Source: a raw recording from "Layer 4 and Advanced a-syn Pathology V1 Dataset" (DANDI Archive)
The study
Alpha-synuclein preformed fibrils, which seed Lewy-like aggregates, were injected into mouse primary visual cortex (V1). Neuronal calcium was then imaged there in vivo, in layer 4 (Scnn1a-Cre:GCaMP8s mice, 3-6 months after injection) and at an advanced stage (Thy1-jRGECO1a mice, 11-13 months).

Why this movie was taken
It is one of many runs following activity after injection; nobody chose it for what it shows. It is a spontaneous activity run from live mouse 1152 at 3 months; the file does not say whether this mouse got fibrils or was a control. Two-photon imaging of GCaMP8s, mainly in layer 4 excitatory neurons; it brightens when they fire and does not label aggregates. Left: fluorescence, fixed contrast. Right: same field, rise above each pixel's 30th percentile in this clip (dF/F), black 0% to white +85%; fine speckle is noise, embossed edges are tissue motion. The clip is 0-59.6 s, 150 frames about 0.4 s apart, each averaging 4 raw frames (10 Hz), so faster changes are blurred. It is an excerpt (raw frames 612-1211 of 3000), rigidly aligned, smoothed and downsized; bleaching is uncorrected. Scale not recorded; the view may be rotated or mirrored.

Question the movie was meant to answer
Which cells, if any, change in calcium signal during this run, when, and how are they related in time and position?

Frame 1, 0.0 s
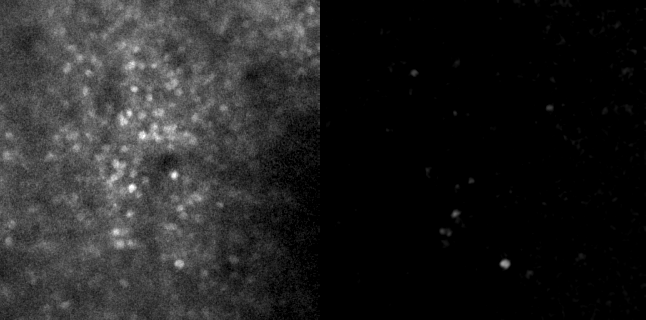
Layer 4 excitatory neurons of primary visual cortex, small and densely packed, fill this field, and GCaMP8s in their cytoplasm brightens when spikes let calcium in through voltage-gated channels. These cells normally take thalamic visual input, excite one another and pass the signal toward layer 2/3, while local inhibition, unlabelled here, keeps firing sparse. With no stimulus driving this run, their activity should reflect ongoing thalamic and recurrent input and the animal's arousal state. The wider study asks whether seeded alpha-synuclein aggregation changes such activity, but this mouse's treatment is not given and aggregates are unlabelled, so pathology cannot be read from these cells.

At the start the population is mostly quiet. One fairly isolated neuron, below the main cluster, stands clearly above its own baseline, and a handful of scattered cells are weakly raised, including a small group between it and the cluster's centre. Their transients may have begun before the clip, so onset and order are unknown. Two of the brightest somata near the centre show little or no rise, so their brightness probably reflects strong expression or high resting calcium rather than a current burst. The dark gaps among the cells are probably blood vessels, and the dim flank may be vessel shadow or sparse expression.

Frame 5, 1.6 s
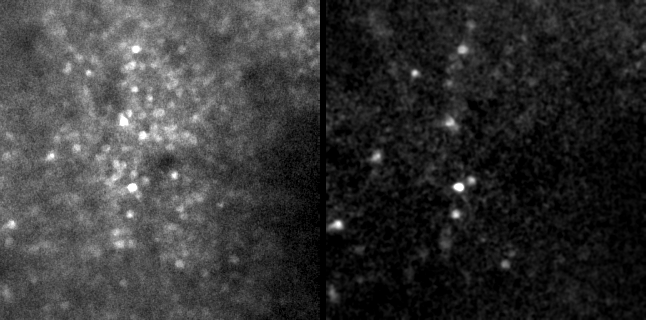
A sparse subset of layer 4 neurons is being recruited, probably by shared thalamic or recurrent drive, while the isolated lower neuron dims only partly, consistent with earlier spiking that has slowed rather than stopped. One bright central soma, flat at first, rises with its immediate neighbour by 0.4 s and becomes the strongest responder by 1.6 s, so its high resting brightness did not mean it was silent. The cell just below it, already weakly raised at the start, jumps at 1.2 s. A neuron at the far lateral edge climbs over the same period, another between it and the cluster follows from about 0.8 s, and two higher in the cluster rise mainly between 1.2 and 1.6 s. This staggered, scattered order shows no clear travelling wave.

A weak diffuse rise by 1.2 s could be neuropil activity, perhaps linked to arousal. It lifts nearly the whole field by roughly a tenth, even the sparse flank, so more detected light is another possibility. Resting somata keep their contrast, which argues against defocus, and the single-cell rises are far larger than the lift.

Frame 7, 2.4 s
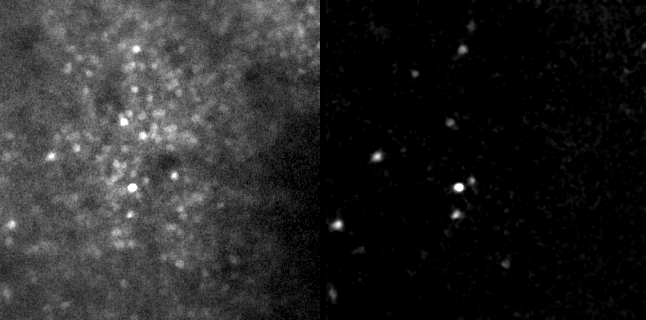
The recruited layer 4 neurons are now separating by how long they stay active: most transients wane while a few persist. The two cells higher in the cluster diverge, one already fading by 2.0 s and the other holding until then before dropping. The bright soma at the cluster's centre also falls, and the strongest responder's immediate neighbour weakens. That responder stays at the display ceiling, so any decline there would be hidden. The lateral edge neuron stays high, and the one between it and the cluster strengthens slightly. GCaMP8s typically decays within a fraction of a second to about a second, so these persistent cells probably kept spiking, while calcium is being pumped out of the others.

The diffuse rise collapses by 2.4 s, consistent with a brief shared neuropil event ending or with a drop in detected light. Resting somata are about as distinct as before, so a change of focus is not needed to explain it. No new strong responder appears, so recruitment has paused.

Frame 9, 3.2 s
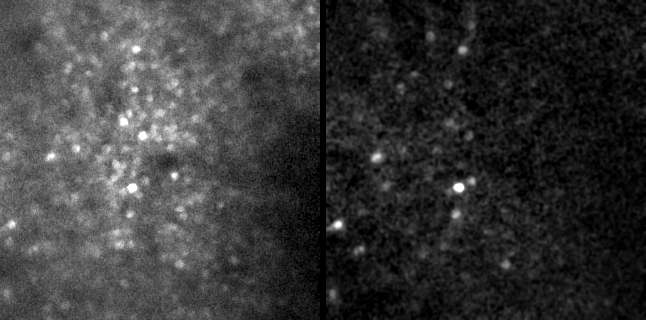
A weak, widespread calcium rise returns to the layer 4 network at 3.2 s, after a near-quiet background at 2.8 s, while the few sustained neurons keep going. The rise even reaches the sparsely labelled flank, and resting somata stay distinct. That favours a brief neuropil increase, perhaps from shared thalamic or arousal input, over defocus, though a global change in detected light could also lift the field.

The strongest responder stays at the display ceiling and the lateral edge neuron stays high, so both are probably still spiking. The neuron between them dips at 2.8 s and then partly recovers, consistent with renewed spikes, while the cell just below the strongest responder keeps waning. A small pair near the lateral edge strengthens gradually. Several weak spots also emerge in the upper cluster at 3.2 s, but they coincide with the diffuse lift and may be partly neuropil. They are scattered, with no visible spread from the active cells.

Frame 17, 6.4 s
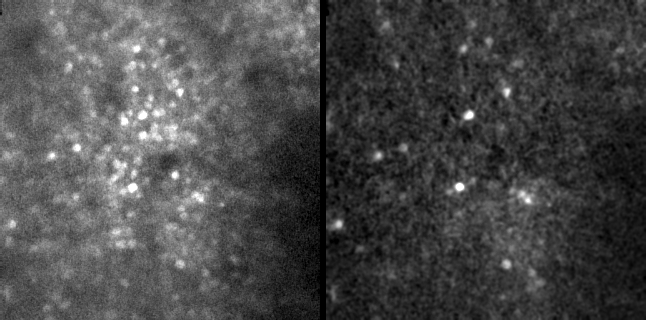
The active layer 4 ensemble is turning over: neurons that held the earlier activity decline while a different set is recruited. By 4.4 s, a neuron across the dark gap from the strongest responder and another beside the intermediate cell have risen. The first falls to about half its peak by 6.0 s, while the second declines more slowly. The cell just below the strongest responder rebounds at 4.4 s, so it was not simply waning as I wrote; it probably fired again before fading. Many weaker somata rise between 3.6 and 4.4 s, among them a bright central one that peaks near 4.0 s.

An upper-central neuron climbs from weak at 5.2 s to strong at 6.4 s, with another above it, while the lateral edge and intermediate cells dim. The strongest responder's signal is also shrinking, though its core is still at the ceiling, suggesting slower spiking.

At 6.4 s a close pair near the sparse flank lights up abruptly within a diffuse patch reaching toward the isolated lower neuron, which rises too. Being regional, this patch is unlike a global light change; local neuropil or out-of-focus cells firing together, perhaps on shared input, probably explain it.

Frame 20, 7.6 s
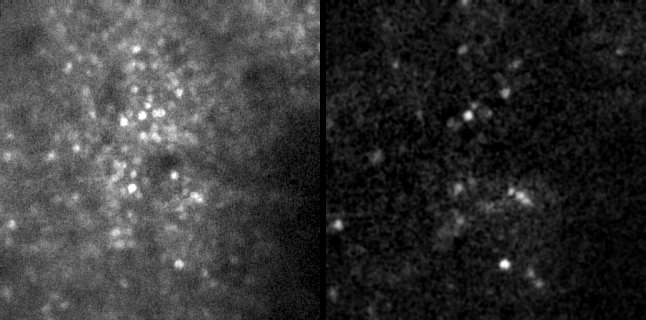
Recruitment moves on to the lower neurons as the earlier central activity winds down. The isolated lower neuron jumps at 6.8 s and stays high, so it probably keeps spiking, a second active episode after its decline at the start. The strongest responder comes off the ceiling and falls to about half of it by 7.6 s, as expected when firing slows or stops and calcium is cleared. The upper-central neuron peaks near 6.8 s and then eases, with weak rises in adjacent somata.

Near the sparse flank, the pair fades by 7.2 s and rises again at 7.6 s, while a neighbour does the reverse, peaking at 7.2 s. That neighbour is the neuron across the dark gap that was active near 4.4 s, now in a second episode. Separate spike bursts probably explain this, so proximity does not guarantee synchrony here, though slight axial motion could contribute. The pair's diffuse patch breaks up, and another appears below the strongest responder at 6.8 s and weakens by 7.6 s, consistent with brief local neuropil or out-of-focus activity. A distant upper-flank cell flashes at 6.8 s, with no visible spread linking these sites.

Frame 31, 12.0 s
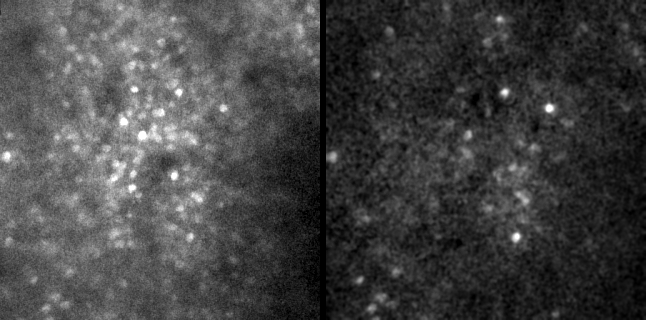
Activity passes to another scattered set of layer 4 neurons as the previous one decays. The upper-central neuron and the isolated lower neuron fade to little or nothing by 11.2 s, while a neuron higher in the cluster, already active, climbs to the display ceiling by 9.2 s and is only modestly lower at 12.0 s. The flank pair peaks together near 8.4 s and declines over several seconds. Both declines outlast normal GCaMP8s decay, so tapering spiking probably continues.

Three recruits differ in pace. A neuron on the cluster's upper flank builds from a faint rise near 8.8 s to the ceiling at 12.0 s, suggesting accumulating spikes. The bright central soma flares at 11.6 s and is already easing at 12.0 s, like a short burst. A neuron between the pair and the isolated neuron, weak earlier, jumps only at 12.0 s, like a burst.

The background nearly empties at 10.4 s, then rises broadly, most around the pair and toward the sparse flank. This probably reflects shared neuropil input, though slight axial motion could contribute. The upper recruit began first, so this rise did not start it.

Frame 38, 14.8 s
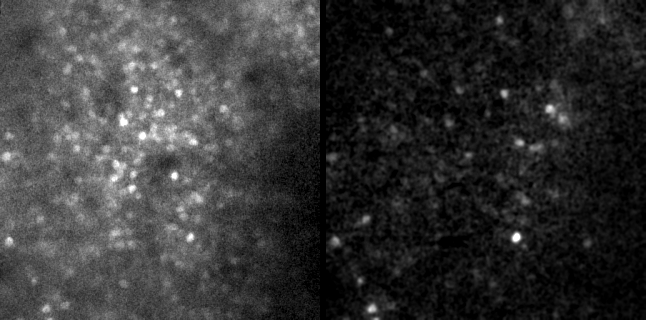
Recruitment becomes locally clustered: the neuron on the upper flank holds its high signal while several immediate neighbours join it. An adjacent soma begins to rise at 12.4 s and persists. Two cells just above appear between 13.6 and 14.0 s, then fade quickly, suggesting brief spiking. By 14.8 s the flank neuron and the one higher in the cluster have both declined. This grouping could reflect shared input or local excitation, but the frames cannot separate them.

Beside the central dark gap, one weakly active cell strengthens gradually, and its neighbour lights up clearly only at 14.0 s. The neuron that jumped at 12.0 s stays at or near the display ceiling throughout, so it probably kept spiking rather than firing the single burst I suggested. The flank pair fades.

Far from these sites, two cells near the lower lateral edge strengthen by 14.8 s, even as the diffuse background falls to near quiet. That suggests their rise is cellular rather than neuropil spillover.

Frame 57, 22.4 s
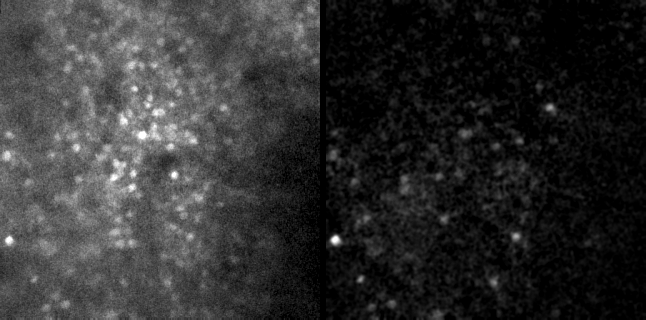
The locally clustered activity breaks up as its members stop at different times, and the strongest signal passes to a neuron at the lower lateral edge. That cell is already strong by 15.2 s, eases at 16.4-17.6 s without falling below about half the display range, then reaches or nears the ceiling at 20.0 s and again at 21.6-22.4 s, so it is probably firing almost continuously at a varying rate. A nearby cell stays moderately active, while another closer to the field's lower border fades.

The neuron that jumped at 12.0 s stays strong through 18.4 s, then falls to weak by 21.2 s, suggesting its sustained spiking tapers off. The upper-flank neuron persists at a moderate level, but its adjacent soma fades by 20.0 s. The neuron higher in the cluster has nearly gone by 17.2 s. Beside the central dark gap, one cell peaks around 18.4-20.0 s after its neighbour weakens. Neighbours may share input, but these divergent courses argue against tightly locked local firing.

Diffuse lifts at 16.0 and 18.4 s subside without matching the single-cell courses, so shared neuropil input, or slight motion, does not account for them.

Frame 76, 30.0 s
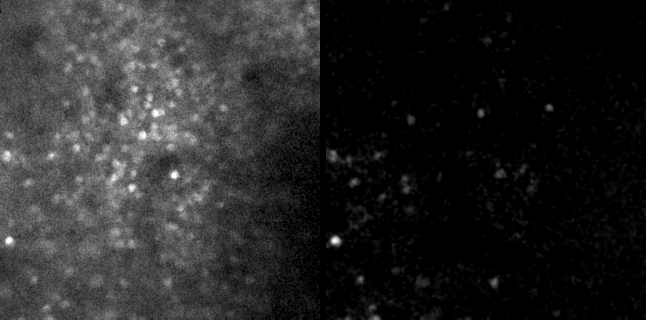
Layer 4 activity thins to one dominant neuron, then restarts weakly elsewhere. The lower lateral-edge neuron stays strong in every frame, dipping from the ceiling to a little over half of the display range at 25.2 s before recovering, so near-continuous spiking continues, although saturation could hide smaller dips. The upper-flank neuron remains clear through 24.8 s, then weakens by 27.6 s. The neuron that jumped at 12.0 s, still modestly active, is lost by 30.0 s, consistent with slowing spikes. A different neuron farther up the lateral edge, raised moderately around 10-14 s, rises again at 23.2-24.8 s before dimming; the lateral-edge neuron of the opening seconds stays silent.

A broad, weak lift at 23.6-24.8 s reaches the sparse flank and empties by 27.6 s; shared neuropil input or a slight optical change could produce it. As it subsides, one soma left of centre strengthens from 25.6 s, peaks near 26.4 s and is weak by 27.6 s, like a short burst.

From the quiet field, two adjacent upper-central neurons and a third, farther off, rise by 28.8 s. One of the pair strengthens by 30.0 s while its neighbour fades, so any common drive did not keep them locked.

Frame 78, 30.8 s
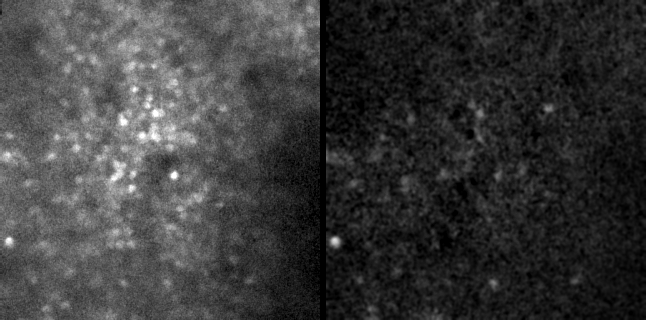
The layer 4 network keeps the same few neurons active, then the whole field lifts at once at 30.8 s without any clear new strong responder. The lower lateral-edge neuron remains strongly raised, so it is probably still spiking. The remaining member of the upper-central pair and the neuron farther off hold moderate signals through 30.4 s and stay visible at 30.8 s, outlasting a single brief burst.

The lift appears within one sampled frame, after a near-quiet background at 30.4 s, and reaches even the sparsely labelled flank. Dark spots appear beside bright central somata at the same moment, as expected if the tissue shifted slightly. Motion or a change in detected light could therefore produce much of this rise. A movement or arousal change in the mouse could both shift the brain and drive shared neuropil input, but behaviour is not shown. The weak central streaks beside those dark spots should not be counted as newly recruited cells.

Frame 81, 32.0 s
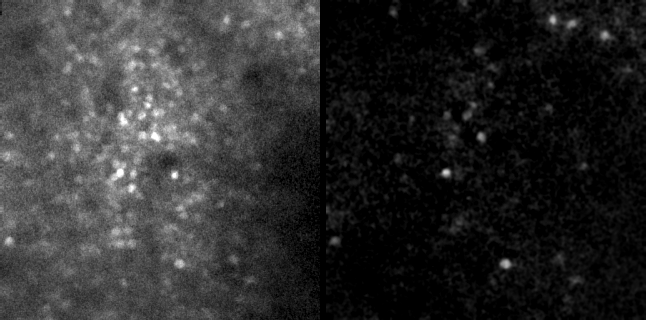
The active layer 4 set is replaced within about a second as the field-wide lift subsides and the lower lateral-edge neuron finally winds down. That neuron, above half the display range since 15.2 s, fades to a weak signal by 32.0 s. Weaker members of the earlier set fade alongside it over one to two seconds, consistent with spiking ending and calcium being cleared.

The isolated lower neuron, in its third active episode, and one in the far upper corner are already raised at 31.2 s and hold moderate signals through 32.0 s. Two near the corner cell become clear by 31.6 s. A soma left of centre climbs more gradually and is among the strongest at 32.0 s. The upper-central neuron active near 6.8 s also returns at 31.2 s. These cells stay raised as the background empties, so they were probably spiking. Their near-simultaneous onset across distant sites hints at shared input, perhaps with an arousal change.

The tissue stays displaced through these frames after a long steady spell, and resting somata lose a little contrast. A small change of imaged plane could therefore contribute to the swap, especially among the weaker cells and the central somata beside dark spots.

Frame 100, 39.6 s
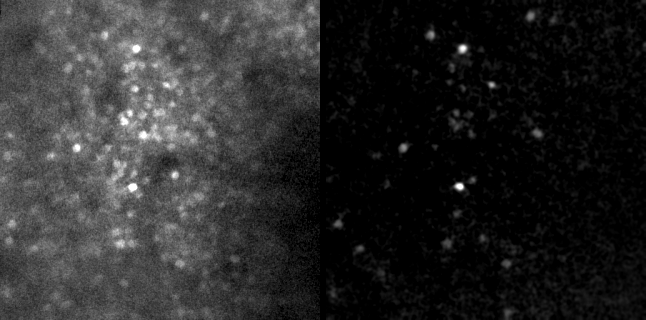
The layer 4 ensemble turns over again: the neurons recruited near 31 s finish, and several neurons from the opening seconds return. The soma left of centre fades by 34.4 s, just as a close neighbour begins a faint rise. That neighbour is the strongest responder of the first seven seconds; it reaches the display ceiling by 37.2 s and stays high, so it probably keeps spiking. The far-corner cells and the isolated lower neuron strengthen at 34.0-34.4 s, then decline; the latter remains weakly raised at 39.6 s.

A neuron at the cluster's top, also active at 1.6-6 s, jumps to near the ceiling at 38.4 s. A lateral neuron active near 4.8 s returns in the same frame, while others appear higher up. Their near-joint onset and shared history hint at a partly recurring ensemble, but nothing visibly spreads between them. The tissue has also come back close to its opening position, so viewing a similar plane could exaggerate the resemblance.

The background lifts at 34.4 s, empties at 36.0 s and returns by 38.4 s, consistent with neuropil activity or slight tissue shift, as dark spots at 34.4 s suggest. The new cells outlast its collapse at 39.6 s, supporting real firing.

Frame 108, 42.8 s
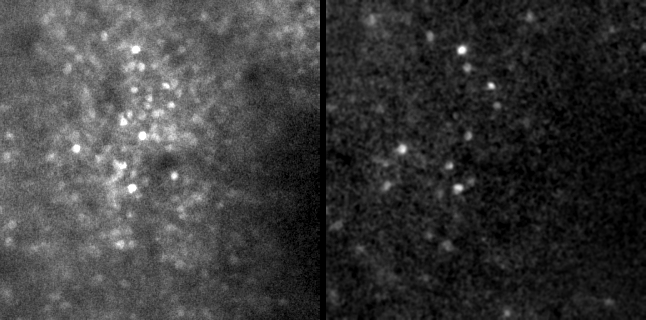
The layer 4 network keeps its main active neurons and adds others around them, rather than turning over fully. The top-of-cluster neuron eases to about two-thirds of the display range by 42.0 s, then strengthens again at 42.4 s, so it is probably still spiking at a varying rate. The cell left of centre eases by 41.6 s, then partly recovers, suggesting slower but continuing firing. A weak central group fades by 40.8 s.

As it fades, a soma in the upper cluster appears within a brief diffuse patch and outlasts it, which supports real firing rather than neuropil spillover. A bright central soma also builds gradually, clearest near 42.4 s.

The field lifts at 42.4-42.8 s, less over the sparse flank, while the tissue holds a steady position, so this uneven rise fits neuropil activity better than movement. A cell just below the top neuron appears during this lift, another left of centre follows at 42.8 s, and a more lateral neuron strengthens markedly. These local rises exceed the background, so they probably include spiking, perhaps from shared input or arousal.

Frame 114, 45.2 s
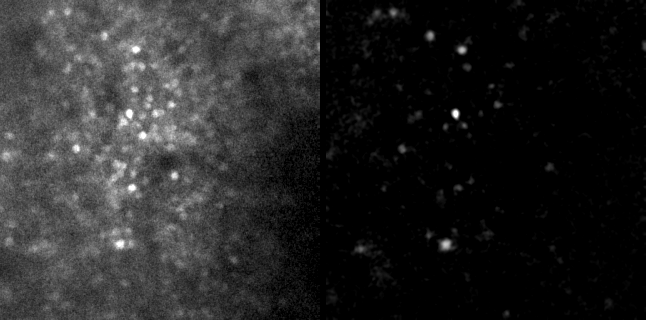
The active layer 4 ensemble turns over again, with the cells recruited around 42 s winding down as a new scattered set takes over. The soma left of centre and the bright central soma weaken first, by about 43.6 s. The more lateral neuron fades more slowly, and the top-of-cluster neuron is still moderately raised at 45.2 s. These unequal declines probably reflect different times of spiking ending or slowing, followed by calcium clearance.

A neuron below the cluster, distinct from the isolated lower one, is weak at 43.2 s, strong by 43.6 s and stays raised, probably firing again after moderate rises near 34.4 and 38 s. A central neuron then goes from weak at 44.0 s to near the ceiling at 44.4 s and holds, as expected from an intense, continuing burst. Two close neighbours rise only weakly with it and fade by 45.2 s; optical spillover could contribute. A cell above the cluster and a pair near the upper border strengthen from 44.4 s.

The background empties at 45.2 s while these recruits persist, so their rise is cellular. Their staggered onsets show no directional spread.

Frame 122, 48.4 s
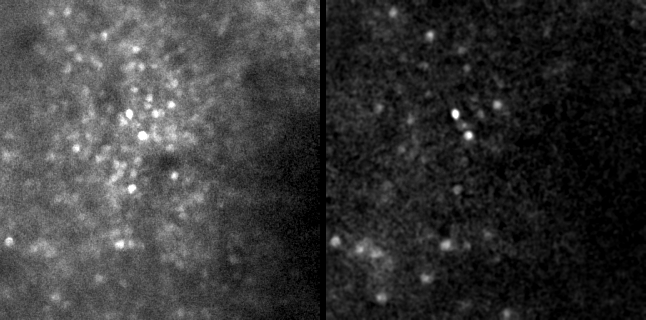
Layer 4 recruitment shifts to a second central soma and a loose group near the lower lateral edge, while the intense central neuron keeps going. That neuron stays at the display ceiling throughout, so it is probably still spiking, although saturation would hide any slowing. The bright soma just below it is barely raised at 45.6 s, moderate by 46.4 s and at the ceiling by 48.0 s; this stepwise build-up suggests accumulating spikes. A weaker soma between them follows from 47.2 s, though spillover could contribute.

The lower lateral cells emerge by 46.4 s and strengthen unevenly, with another appearing nearby at 47.2 s, so shared or local input is possible but not tightly locked. Meanwhile, the top-of-cluster neuron fades, and the neuron below the cluster declines until 47.2 s, then partly recovers.

The background, nearly empty until 46.4 s, lifts gradually and least over the sparse flank, consistent with growing neuropil activity. The first recruits precede it, so it did not trigger them, but it may inflate later weak rises.

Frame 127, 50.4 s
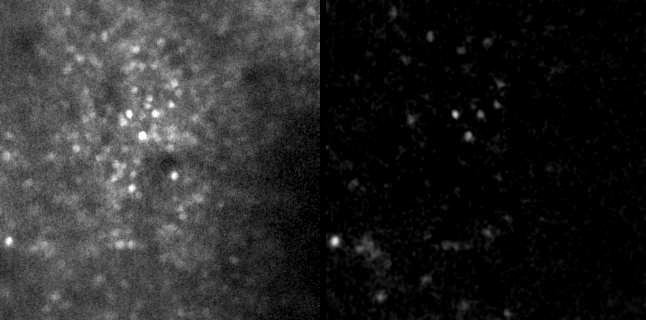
Layer 4 activity contracts as most of the current ensemble winds down and the lower lateral-edge neuron strengthens. The neuron below the cluster dims steadily and is nearly back to baseline by 50.0 s, as expected when spiking stops and calcium is cleared. The intense central neuron also shrinks gradually. The soma below it dips at 49.2 s, returns to the ceiling at 49.6 s and is only moderate by 50.4 s, so it probably fired again before slowing. The weak soma between them fades by 49.2 s while both stay bright, making spillover a less likely explanation for its earlier rise.

The background ebbs by 49.2 s, partly returns at 49.6-50.0 s and empties at 50.4 s. That last field-wide drop may exaggerate the central declines, but the edge neuron brightens against it while its diffuse neighbouring group weakens. Its rise is therefore probably renewed spiking rather than neuropil, again on a separate course from its neighbours.

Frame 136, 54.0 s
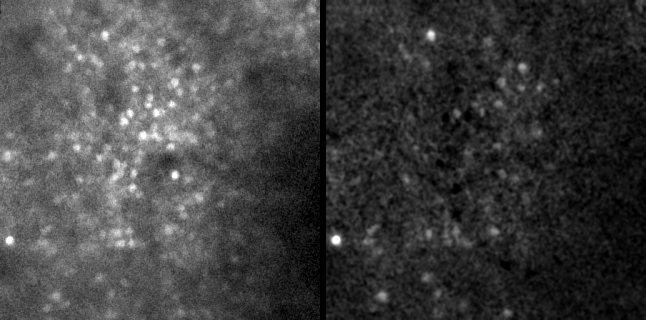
Layer 4 activity passes from the fading central neurons to a few cells higher in the network, while the lower lateral-edge neuron keeps going. A soma across from the waning central cells strengthens by 51.2 s and fades from about 52.0 s, so it probably fired a brief burst while its neighbours were already slowing; being close together did not lock them.

Two neurons on the cluster's upper lateral side are clear by 52.0 s. The outer one strengthens by 52.8 s and both persist at 54.0 s, suggesting continued spiking. A cell near the upper border, faint at 52.8 s, jumps by 53.6 s and brightens further. This is a staggered order, with no visible spread joining the sites. The edge neuron stays at the display ceiling from 51.2 s, supporting renewed, sustained firing.

The field-wide lift at 54.0 s comes with dark spots among the central somata, so tissue shift may contribute alongside neuropil input. The new strong responders preceded it.

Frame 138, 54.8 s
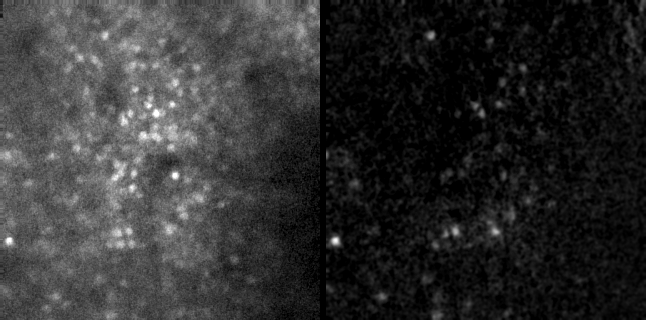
Layer 4 activity contracts again, leaving the lower lateral-edge neuron, a fading upper-border cell and a few weaker somata above a background that begins to drop at 54.4 s and is about a third of its 54.0 s level by 54.8 s. The upper-border cell and the upper lateral neurons dim steadily, consistent with slowing spikes and calcium clearance, while the edge neuron stays strong and is probably still firing.

Against this decline, two adjacent central somata become clear at 54.4 s, and the brighter one is already weaker by 54.8 s, like a short burst. Below the cluster, one soma in a compact group and another across a gap, both weakly raised at 54.0 s, stay raised as the background falls, so local spiking is plausible, perhaps from shared input.

The tissue also jumps at 54.4-54.8 s after several seconds with only small position changes, so movement probably contributes to the general fall and could distort these modest rises. I would not read the collapse as purely neuronal silence.

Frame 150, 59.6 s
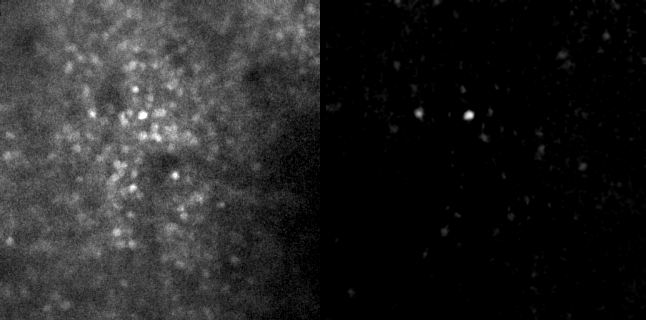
Layer 4 activity passes through one last small ensemble and contracts to two neurons by the end of the clip. The lower lateral-edge neuron drops to a faint signal by 56.4 s, so its renewed firing probably ended. Below the cluster, three cells in a short row peak in turn: the lowest near 54.8 s, the middle at 56.0 s and the upper by 56.4-57.2 s. Local excitation could produce this, but so could separate bursts, and the tissue is at its most displaced then.

The upper-central neuron is moderately raised from 56.0 s, dips at 57.2 s, strengthens at 57.6 s and reaches the ceiling at 58.0 s, when a neuron across the upper dark gap and a soma just below it also peak. The same soma below rose with it near 31 s, whereas the neuron across the gap was not clearly raised then. Their shared timing hints at common input. The soma below fades by 58.8 s while the other two persist, suggesting continued spiking.

The background lifts at 56.4 s and again at 57.6 s, then empties by 58.4 s. Reduced neuropil activity could contribute, but such a uniform drop also fits axial motion or less detected light, so weaker cells may be hidden rather than silent.

